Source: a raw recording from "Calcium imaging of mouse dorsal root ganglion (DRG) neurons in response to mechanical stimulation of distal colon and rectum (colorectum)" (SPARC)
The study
The authors remove mouse colorectum with its spinal nerves and dorsal root ganglia (DRG, T12 to S1) still attached, keep them in 32–34°C Krebs solution, stimulate the colorectum mechanically (distension, mucosal shear) and then chemically (acidic hypertonic solution, inflammatory soup), and image which DRG neurons respond and where they lie.

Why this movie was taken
It is one of many recordings made to map colorectal sensory neurons. It shows the S1 ganglion of mouse 20201006 (saline group; sex and age not given). The file name indicates graded distension, 15 to 60 mmHg. VGLUT2 sensory neurons express the calcium sensor GCaMP6f (brighter when calcium rises); few of them serve the colon. Left: widefield fluorescence, reduced in size. Right: the aligned field, each spot's rise over baseline relative to its surroundings (black none, white 6%), lightly smoothed; it hides field-wide changes, and movement, focus shifts or debris can light it up. Rings or crescents are probably dust. 175 frames, one in 7 of 1225, so brief events can be missed. No time stamps, scale or stimulus times; complete recordings last about 30 to 35 s. It may be uneventful.

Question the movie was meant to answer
Do any neurons in this ganglion change their calcium signal during colorectal distension, and if so which, when and for how long?

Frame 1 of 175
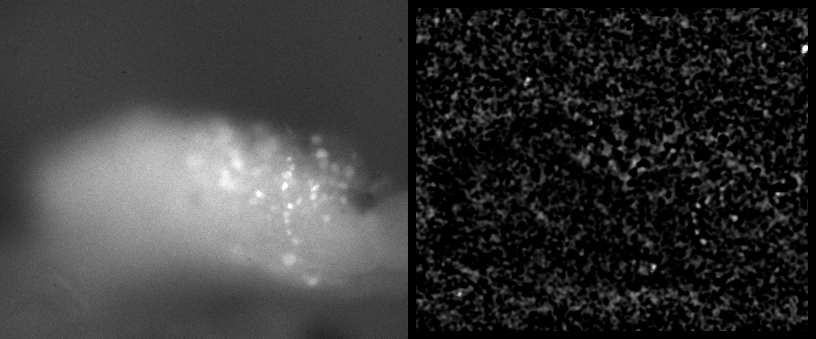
The S1 ganglion holds the cell bodies of sensory neurons whose peripheral axons run to pelvic targets, including the colorectum, and whose central branches enter the sacral spinal cord. When the gut wall stretches, mechanically gated channels in the afferent endings depolarise them, and spikes travel up the axon to the ganglion. Spikes that invade the soma open voltage-gated calcium channels, and GCaMP6f in the VGLUT2 neurons brightens within tens to hundreds of milliseconds, then fades more slowly as calcium is pumped out and buffered. Graded distension should therefore pick out the few colonic afferents among many that serve other organs, and probably separate low-threshold from high-threshold ones.

At this moment the ganglion appears quiet. Rounded somata are resolved mainly toward one end, some crisp and others blurred by depth, while the rest glows diffusely, probably from out-of-focus neurons, fibres and tissue autofluorescence. Bright somata are not necessarily firing: resting calcium, GCaMP6f expression and depth all set baseline brightness. The rise-over-baseline map is mostly fine speckle, and its few small bright points, some among the resolved cells, cannot be called responses from one frame. Neither does it tell us whether distension has begun.

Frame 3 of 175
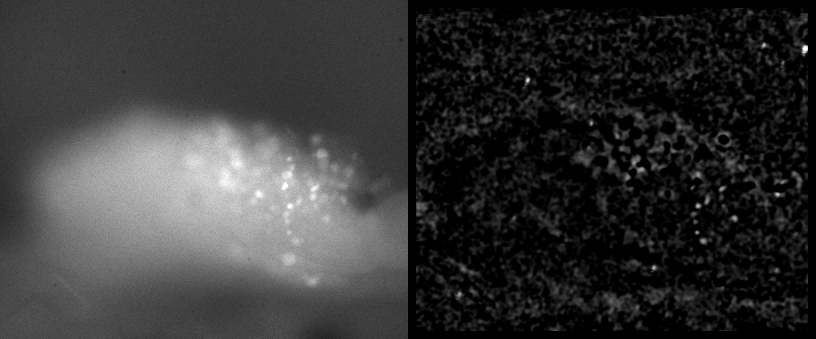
Over this fraction of a second (about 0.4 s, if the recording has the usual length), no neuron shows a convincing calcium rise, although GCaMP6f is fast enough to reveal the start of a strong burst. Resolved somata keep their brightness and positions. The short row of small, crisp cells is slightly above baseline in the map, but it was already so at the start, so this is not a new onset. It could reflect slightly raised resting calcium or a small focus offset.

As the speckle fades, probably through the map's smoothing, many somata stand out as dark discs, and one near the ganglion's edge has a bright rim around a dark centre. Firing should brighten the cell body itself, since calcium entering across the membrane spreads through the cytoplasm. A rim with a dark centre therefore fits slight defocus better. The ganglion still looks quiet, and these frames cannot show whether the colorectum is being stretched.

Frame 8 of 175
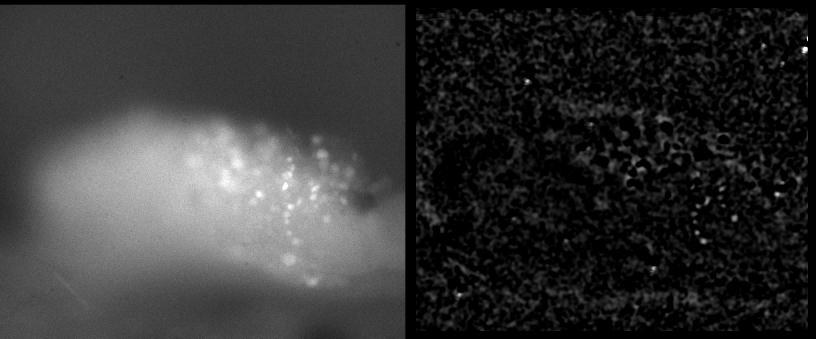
The colorectum is probably being distended for the first time at the end of this interval. From frames 7 to 8 the whole ganglion starts to slide, leaving blank margins in the aligned picture, as expected if a stretched gut tugs it through its attached nerve. Two sister recordings of this ganglion, and one of an L6 ganglion from another mouse under distension, start to shift at the same frames, while a mucosal-shear recording does not. A timed pressure step therefore fits better than bath flow or settling, although pressure itself is not recorded.

No neuron has clearly fired by frame 8, which is only about 0.2 to 0.4 s into the shift if the recording has the usual length. The resolved somata keep their brightness. The row of small cells stays slightly raised, then weakens a little, and the rim around the edge cell fades with it. Cells at different places fading together, with no onset, fit a shared change of position or focus better than calcium being cleared from separate neurons. A response to this stretch should fill a whole soma and keep changing while the ganglion holds still.

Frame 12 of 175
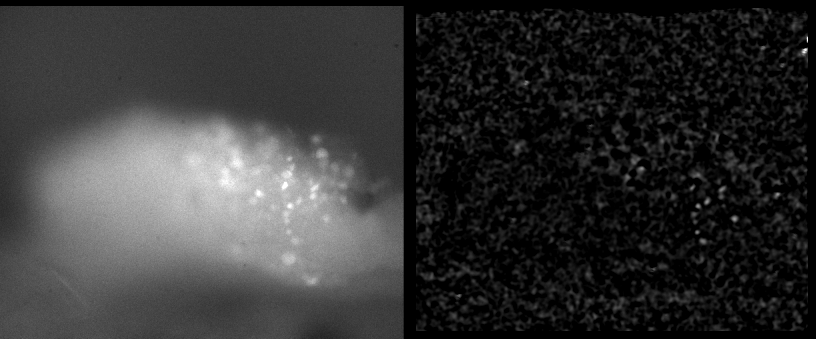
The colorectum probably stays distended, because the ganglion finishes sliding by about frame 11 and then holds its new position. No neuron answers the onset strongly. Mechanically gated channels in a stretch-sensitive ending should open as the wall strains, and a brisk volley would have loaded its soma with calcium within these frames (about 0.8 s if the recording has the usual length). Silence therefore suggests that few afferents in this focal plane respond promptly to this step, probably the lowest pressure.

A deep, blurred soma near the ganglion's lower margin, beside the larger soma at the end of the row of small cells, brightens by about 1% at frames 10 to 11. That could be a spike or two diluted by scattered light, but it is near the noise and the tissue has only just settled. A faint patch in the hazy region at frames 11 to 12 does not rise above noise in the fluorescence, so I do not count it as a response.

Bands along the margins fade with the change of position, while the row of small cells remains slightly raised, so a small focus offset or raised resting calcium both remain possible for the row.

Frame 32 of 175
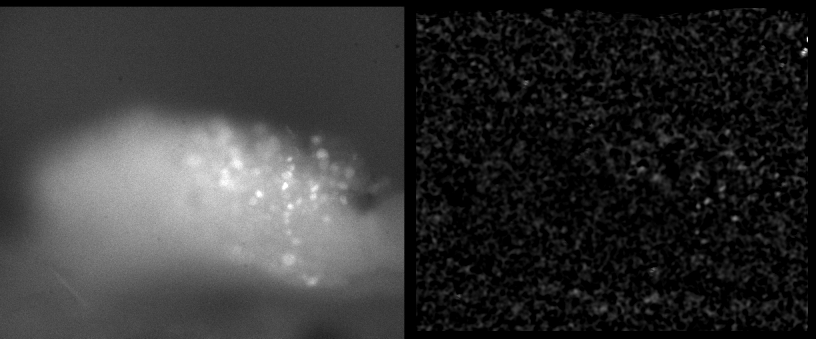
One neuron fires twice during what is probably the first distension step. A filled spot appears between the brightest cluster and the row of small cells, peaks at frame 14 and is gone by 18; it returns at the same site, peaks at frame 23 and is nearly gone by 27. Each event lifts the soma's fluorescence about 4% above its quiet level and lasts roughly 1 to 1.4 s if the recording has the usual length, as expected when a few spikes open voltage-gated channels and pumps then clear the calcium. The ganglion holds its shifted position throughout both events, so movement does not create them. The first comes about 1 s after the shift began. The neuron then falls silent from about frame 28 although the tissue is still displaced, so it does not follow the stretch tonically.

A soft glow gathers from frame 30 at a hazy site next to it, towards the brightest cluster. It starts before the tissue moves, so a second neuron may be rising weakly.

At frame 32 the ganglion springs partly back, which suggests that the pressure is released. The displacement has then lasted about 5 s, matching the 5 s steps of the published protocol [PMC6513768]. Several cells in the row dim together around then, as a shared shift would make them do.

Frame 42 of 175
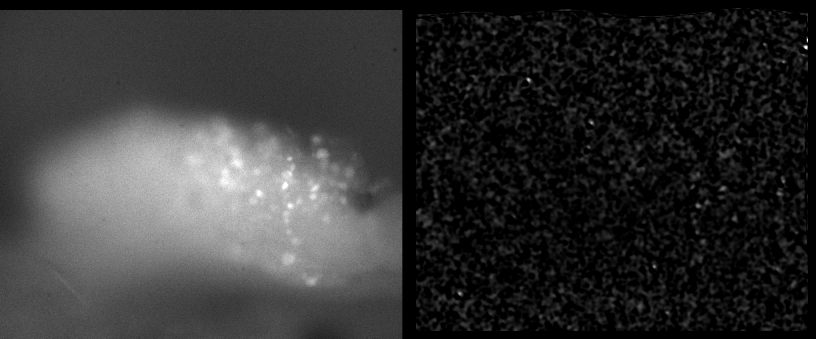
The gut is probably unloaded for most of this stretch and is then distended again. The ganglion rests in its partly returned position from frame 34 to 39, and at frames 40 to 41 it slides further than the first time, as a second, higher pressure step would pull it. The two sister recordings and the L6 recording shift at the same frames.

The neuron that fired during the first step fires weakly between the steps: its site brightens at frames 34 to 36 and fades by 39. Its rise is smaller than before, but it comes while the tissue is still and probably unstretched, so this neuron does not need gut distension to spike. The soft glow beside it declines over frames 33 to 37, about 1 s if the recording has the usual length. That gradual fall in place fits calcium clearing from a weakly active neighbour, though the return of the tissue at frame 32 leaves some doubt.

No soma responds by frame 42, about 0.4 s into the second shift. The row of small cells reappears and fades with position, which argues against a shared change in their resting calcium. The brightest point in the map lies outside the ganglion and is dust.

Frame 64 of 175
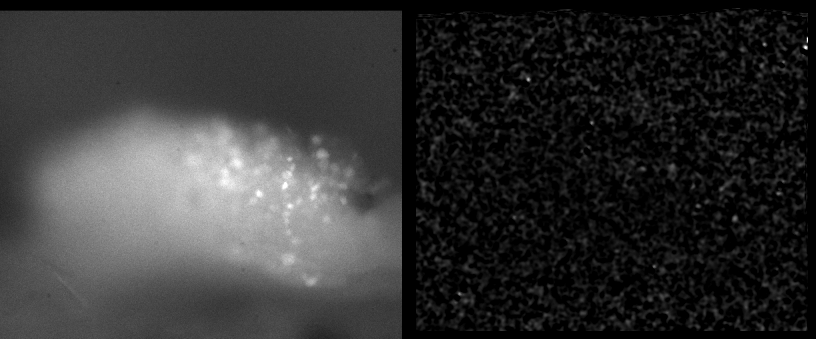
Two neurons fire while the gut is probably held at its second distension step. The neuron between the brightest cluster and the row of small cells flickers at frames 43 to 49 and then gives a stronger burst at 52 to 58, peaking at 55 to 56 as a compact filled spot. A deeper neuron near the lower margin, beside the larger soma at the end of the row, rises at frame 51, dips at 55 to 56, rises again at 57 to 62 and is nearly back to baseline by 64. If the recording has the usual length, that is about 2.6 s with two peaks, which fits two volleys loading the soma, each followed by partial clearance. Its rise is only about 2%, spread over a soft, round patch where the fluorescence shows haze, so its true signal is probably diluted by scattered light.

The ganglion holds still throughout, so neither event comes from the shift itself. The deep neuron starts about 2 s after the step began, later than a brisk stretch receptor would, so slow recruitment by sustained pressure or coincidence could explain it. The first neuron is no more active at the start of this higher step than during the first one, and it flickers faintly again at 63 to 64. A pressure-graded response is not evident in either cell.

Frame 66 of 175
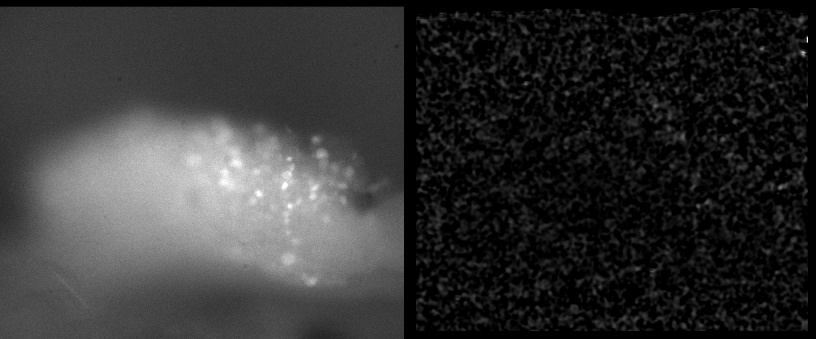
The gut is probably released from its second distension step: the ganglion springs back at frames 65 to 66, about 5 s after it was pulled out if the recording has the usual length, and the sister recordings return at the same moment. Neither neuron active during that step starts a new burst in these two frames. The deep neuron near the lower margin is almost back to baseline, and most of its decline came before the tissue moved. Its spikes had therefore probably slowed or stopped before the release.

The first neuron's faint flicker from frames 63 to 64 fades to a low level. Several other points brighten at frame 66, one beside the dark notch at the ganglion's edge and others near the upper margin. They lie far apart and light up together as the tissue returns, so movement of sharp edges explains them better than several afferents firing at once. A release-sensitive neuron would be expected to fire now, as the wall recoils, but none has done so yet.

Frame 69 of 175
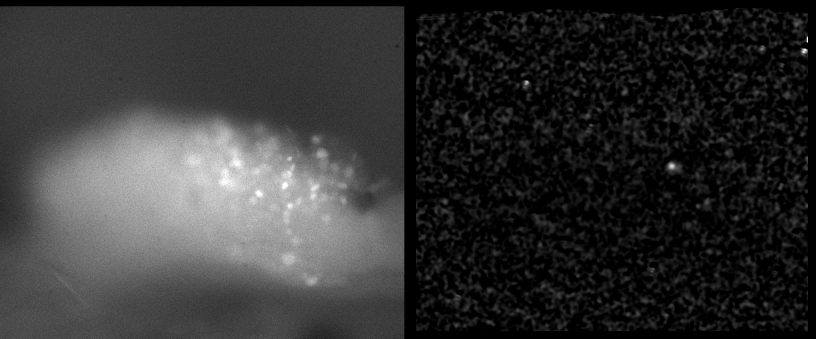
The first neuron begins its strongest burst so far, just after the gut has probably been released. Its site is low at frame 66, a compact spot appears at 67 and it is strong at 68 and 69, within roughly 0.4 s if the recording has the usual length. It lies between the brightest cluster and the row of small cells, the same place where the earlier, smaller bursts appeared. Such a fast rise fits a volley of spikes invading the soma and opening voltage-gated calcium channels, with GCaMP6f not yet showing clear decay.

The ganglion stays in its returned position over these three frames, so the rise is not the shift itself, which came at frames 65 to 66. Brighter, sharper somata nearby do not light up, and the spot is filled rather than paired or crescent-shaped, which favours firing in one cell. Because the wall is probably no longer stretched, a pressure-driven burst is unlikely. Recoil of the gut wall, a rebound after the step, or ongoing irregular discharge could each explain the timing, and one such coincidence cannot choose between them.

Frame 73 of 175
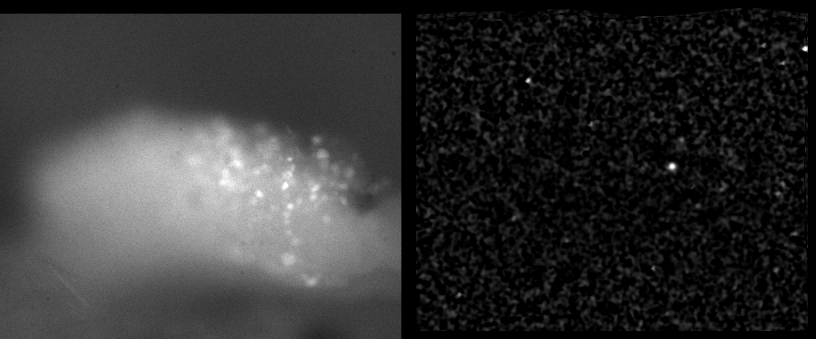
The first neuron keeps its calcium high between two distension steps. Its spot strengthens to frame 72 and is barely weaker at 73, about 1 to 1.2 s after onset if the recording has the usual length. In these neurons GCaMP6f resolves single spikes at up to about 4 Hz and fuses into a raised signal at 8 Hz [PMC6513768], so a sustained climb suggests that several spikes per second are reaching the soma and that calcium entry is outpacing extrusion, although the sampling here is too sparse to count them.

The tissue stays in its released position through frame 72, so the whole climb happens without evident stretch. That weakens the idea of a slowly adapting afferent held active by pressure. At frame 73 the ganglion is pulled out again, further than before, as a third and higher step would do. Dust outside the ganglion lights up with that pull, while the neuron was already near its peak. Its neighbours stay near baseline, and a faint point just above it at frame 73 coincides with the shift, so it is not yet a second responder.

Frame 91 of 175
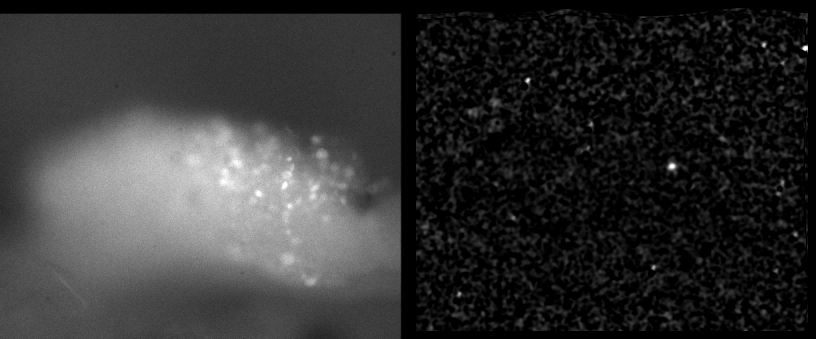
The first neuron falls silent as the third distension step probably begins, then starts again while the step is held. Its calcium halves in about 0.4 to 0.5 s, reaches baseline by frame 79, stays there to 82 and climbs from frame 83 to a plateau at 87 to 91 in the same place, if the recording has the usual length. The fall starts as the ganglion is pulled out at frame 73, the opposite of an excitatory onset response, and the restart comes about 2 s into the hold. The plateau is about 7% above the quiet level, so the soma is probably receiving repeated spikes fast enough for their calcium to add up.

The ganglion and the dust specks hold still through both the pause and the restart, so a tissue shift does not explain either. Delayed recruitment by sustained pressure is possible, but the neuron was just as active between the steps, so an irregular ongoing discharge fits at least as well.

No second neuron clearly joins in. A small, faint spot just beside it at frames 80 to 84 is too weak to call a responder. A shape-changing haze by the ganglion's upper margin, at frames 85 to 91, looks more like defocused debris or edge movement than a soma.

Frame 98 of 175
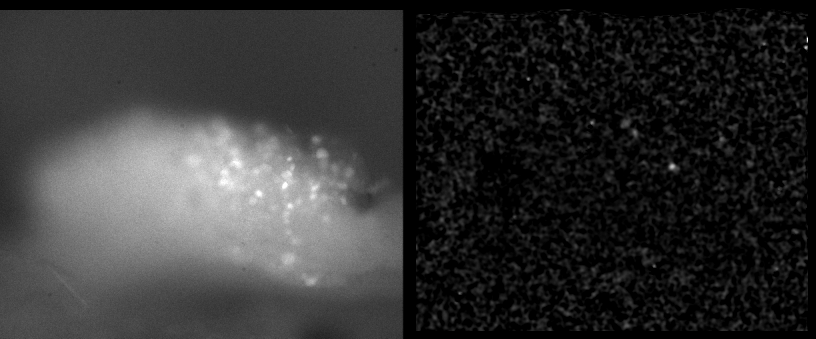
The first neuron's discharge is probably slowing during the last part of the third distension step. Its filled spot, at its plateau to frame 91, declines to about two thirds by 95, recovers slightly at 96 to 97 and is weaker at 98. This episode has now lasted about 3 s since frame 83 if the recording has the usual length. One brief burst would have decayed much sooner, so spikes are likely still reaching the soma, perhaps at a falling or irregular rate. Adaptation of the ending to a held stretch could do this, but so could an ongoing discharge waning by itself.

At frame 98 the ganglion springs back, which suggests that the third step ends after about 5 s. Most dust specks dim sharply with that shift while the neuron remains visible, which favours calcium over debris; the decline began well before the tissue moved.

A faint patch emerges at frames 97 to 98 among the blurred somata near the upper margin, but the simultaneous shift makes it doubtful as a neuron. The haze farther along that margin changes shape beside a dark patch and then disperses, as moving defocused material would.

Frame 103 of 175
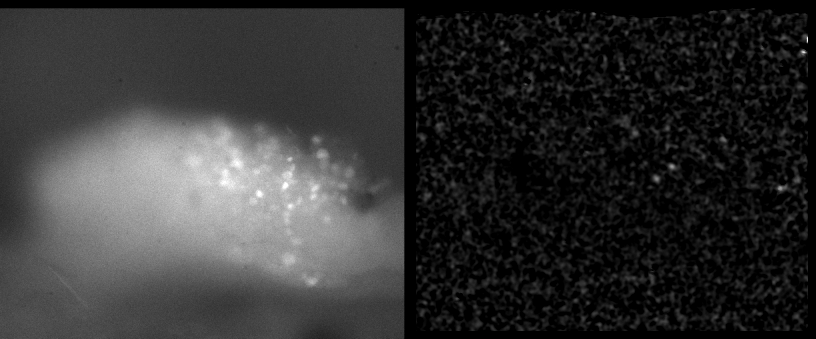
The first neuron is probably still receiving spikes after the gut has been released from the third step. Its calcium sags at frames 99 to 100, then recovers at 102 in the same place without returning to baseline. Over this roughly 1 s (if the recording has the usual length), that fits irregular firing, with extrusion briefly outpacing entry before more spikes reload the soma. The ganglion holds its returned position from frame 100, so movement is not a likely cause of the recovery, and stretch is not needed for it.

A second neuron joins it. A small filled spot gathers beside the first, towards the brightest cluster, barely at frame 101, more at 102 and clearly at 103. It lies where a soft glow appeared around frames 30 to 36, so this may be the same weakly active neighbour, now firing harder. The spot by the dark notch and others at crisp edges also brighten after the release, and those are more likely to be displaced edges. Two neighbours active together with no evident stretch suggest either a shared input other than gut pressure or independent ongoing discharge that happens to overlap.

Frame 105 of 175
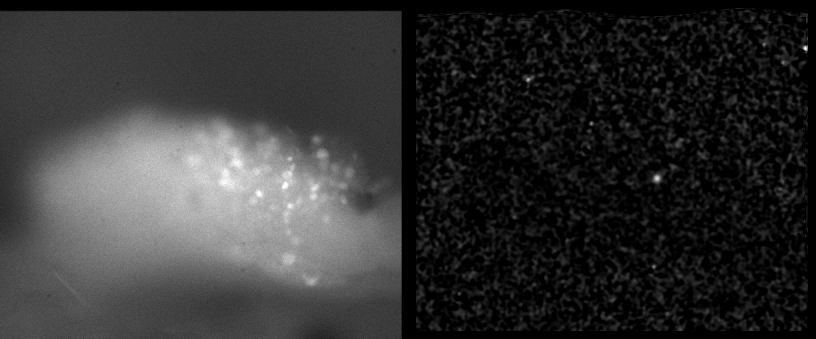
A second neuron is now the more active cell, while the first declines. The newcomer beside it, towards the brightest cluster, strengthens at frame 104 and again at 105 into a compact filled spot, about 0.8 s after its first trace at 101 if the recording has the usual length. The steady climb suggests that successive spikes are adding calcium faster than the soma can clear it. The first neuron dims to a remnant, as expected if its spikes slow or stop. Both spots were visible together at 103, so this is not one soma displaced.

At frame 105 the ganglion begins to be pulled out again, and the dust above it lights up, as a fourth distension step would cause. The second neuron's rise was already well under way by then, so this stretch cannot have started it. The first neuron's fall had likewise begun before the pull. Different activation histories could explain the handover, but so could two independent discharges overlapping by chance.

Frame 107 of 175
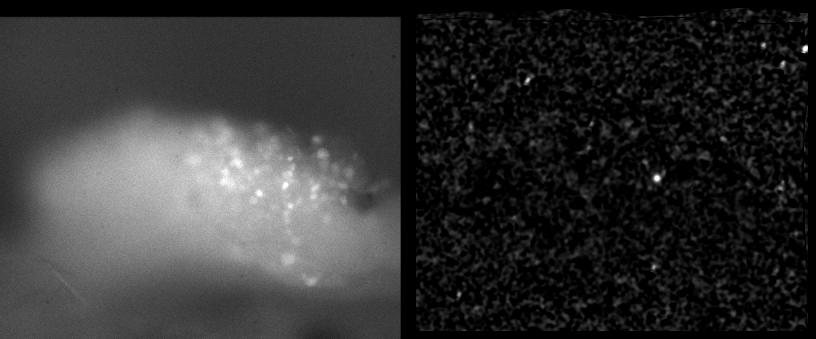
The second neuron reaches its calcium peak as the gut is probably stretched to its highest step. Its spot grows brighter and rounder through frame 107 without moving, about 1.2 s after its first trace at 101 if the recording has the usual length, and stands about 6% above its quiet level. With GCaMP6f, a climb this long suggests that spikes are still invading the soma and calcium entry through voltage-gated channels is outrunning extrusion; one brief burst should have peaked by now. The first neuron leaves at most a faint tail at 106, so its firing has probably slowed or stopped.

At frames 105 to 106 the ganglion makes its largest slide so far, as a fourth and highest pressure would cause. Dust outside the ganglion and small points near the lower margin brighten with it, so I do not count those as responders. The new stretch might add spikes to the second neuron's discharge, but its climb keeps the same slope through the slide, and its onset came before it. No other soma clearly joins in, so the strongest step has not yet recruited a visible high-threshold afferent.

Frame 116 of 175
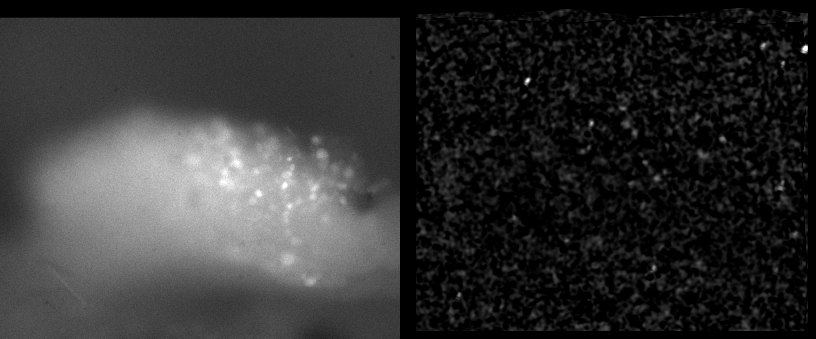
The second neuron has probably stopped firing or slowed, and its soma is clearing calcium even though the gut is probably still held at its highest stretch. Its spot halves by about frames 113 to 114 and keeps over a third of its peak at 116, in one place throughout. If the recording has the usual length, the half-decay takes about 1.3 s, roughly three times as long as in the first neuron. Slower extrusion, stronger buffering or a few trailing spikes could each explain that. The decline during a held step argues against a discharge driven tonically by pressure.

The first neuron restarts briefly: a small filled spot returns at its site at frames 110 to 111 and is gone by 114, about 0.8 s. It comes about 1 s after the step began, but it is weaker than the bursts this neuron gave without stretch. The ganglion and the dust hold steady over these frames, so movement does not explain either change.

Weak patches near the upper margin and a soft glow by the row of small cells have no distinct onset, so they are not responders.

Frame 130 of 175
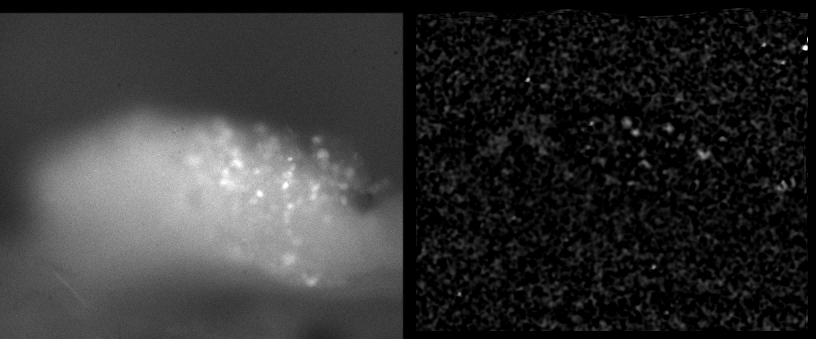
Both active neurons fall quiet while the gut is probably held at its highest stretch. The second neuron's remaining calcium drains slowly and is close to baseline by about frame 123, so its whole episode since 101 lasted about 4 to 4.5 s if the recording has the usual length. The first neuron shows no rise from frame 117 to 130, extending a silence of about 3 s, its longest so far. An afferent excited in proportion to pressure would do the opposite, so this stretch either fails to drive the neuron, suppresses it, or coincides with a pause in irregular discharge.

At frame 130 the ganglion springs back sharply, so the fourth step probably ends here after about 5 s. A haze over the cell-poor region and patches among the blurred somata near the upper margin brighten with that return, so movement or focus explains them better than a group of afferents recruited together. The patches and the glow by the row of small cells have also brightened slowly and steadily since the recording began, through stretch and release alike, which fits focus drift better than low-rate firing.

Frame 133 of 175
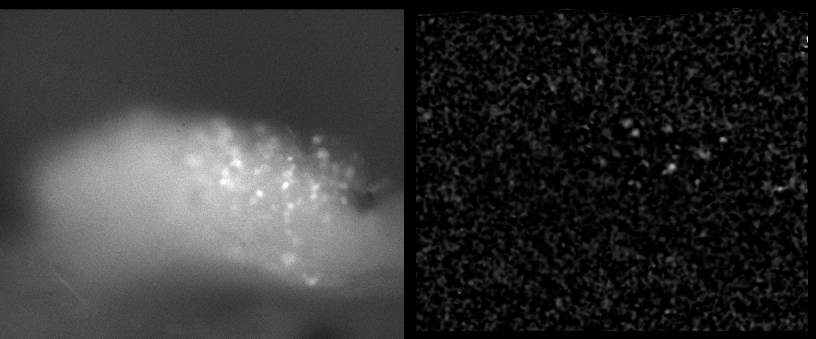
The first neuron starts firing again just after the gut has probably been released from its highest stretch. Its site is silent at frame 130, clearly raised at 131 and a strong filled spot at 132 and 133. If the recording has the usual length, the rise takes about 0.4 s, as expected when a new burst loads the soma with calcium. The tissue is still settling back, but the spot sits on the earlier site, and dust dims while it brightens, so the shift is not its likely source.

A rise at this site has now followed three of the four releases within about 0.6 s (frames 35, 67 and 131). Recoil of the wall or rebound after a suppressing stretch could do that. This neuron bursts so often, however, that about one in five random alignments would match as well, so the link is only suggestive. The second neuron stays near baseline, and the deep neuron near the lower margin shows a faint bump close to noise.

The paired patches near the upper margin remain at the level they had drifted up to, with no onset of their own, so they are not convincing neurons.

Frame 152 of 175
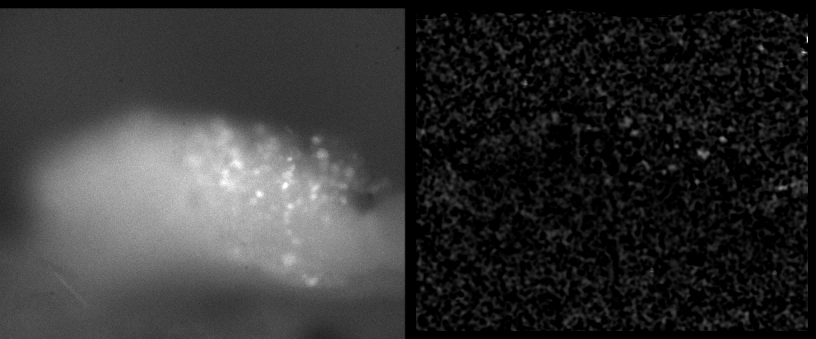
Three neurons fire while the gut is probably no longer distended. The ganglion stays close to its returned position, so this activity does not depend on a held stretch. The first neuron's calcium drains to baseline by frame 139, about 1.2 s after its last peak if the recording has the usual length, stays there to 147 and rises again at 148, peaking at 149 to 150 and falling by 152. The repeated return after full clearance fits intermittent bursts better than tonic discharge.

During that silence the second neuron rises weakly at frame 139, peaks at 141 to 142 and fades over the next second. Its slow decay resembles that of its earlier, larger event. The deep neuron near the lower margin brightens at 142 to 144 as the same soft patch seen before. Both rises are only 1 to 2%, so they probably reflect few spikes or strong dilution by scattered light. Their overlap could mean a shared input, but two weak events cannot show it.

The paired patches and the glow by the row of small cells flicker without a clear onset, as a lasting focus offset would. A bright patch at 136 lies just outside the ganglion and vanishes by 139, so it is probably passing debris.

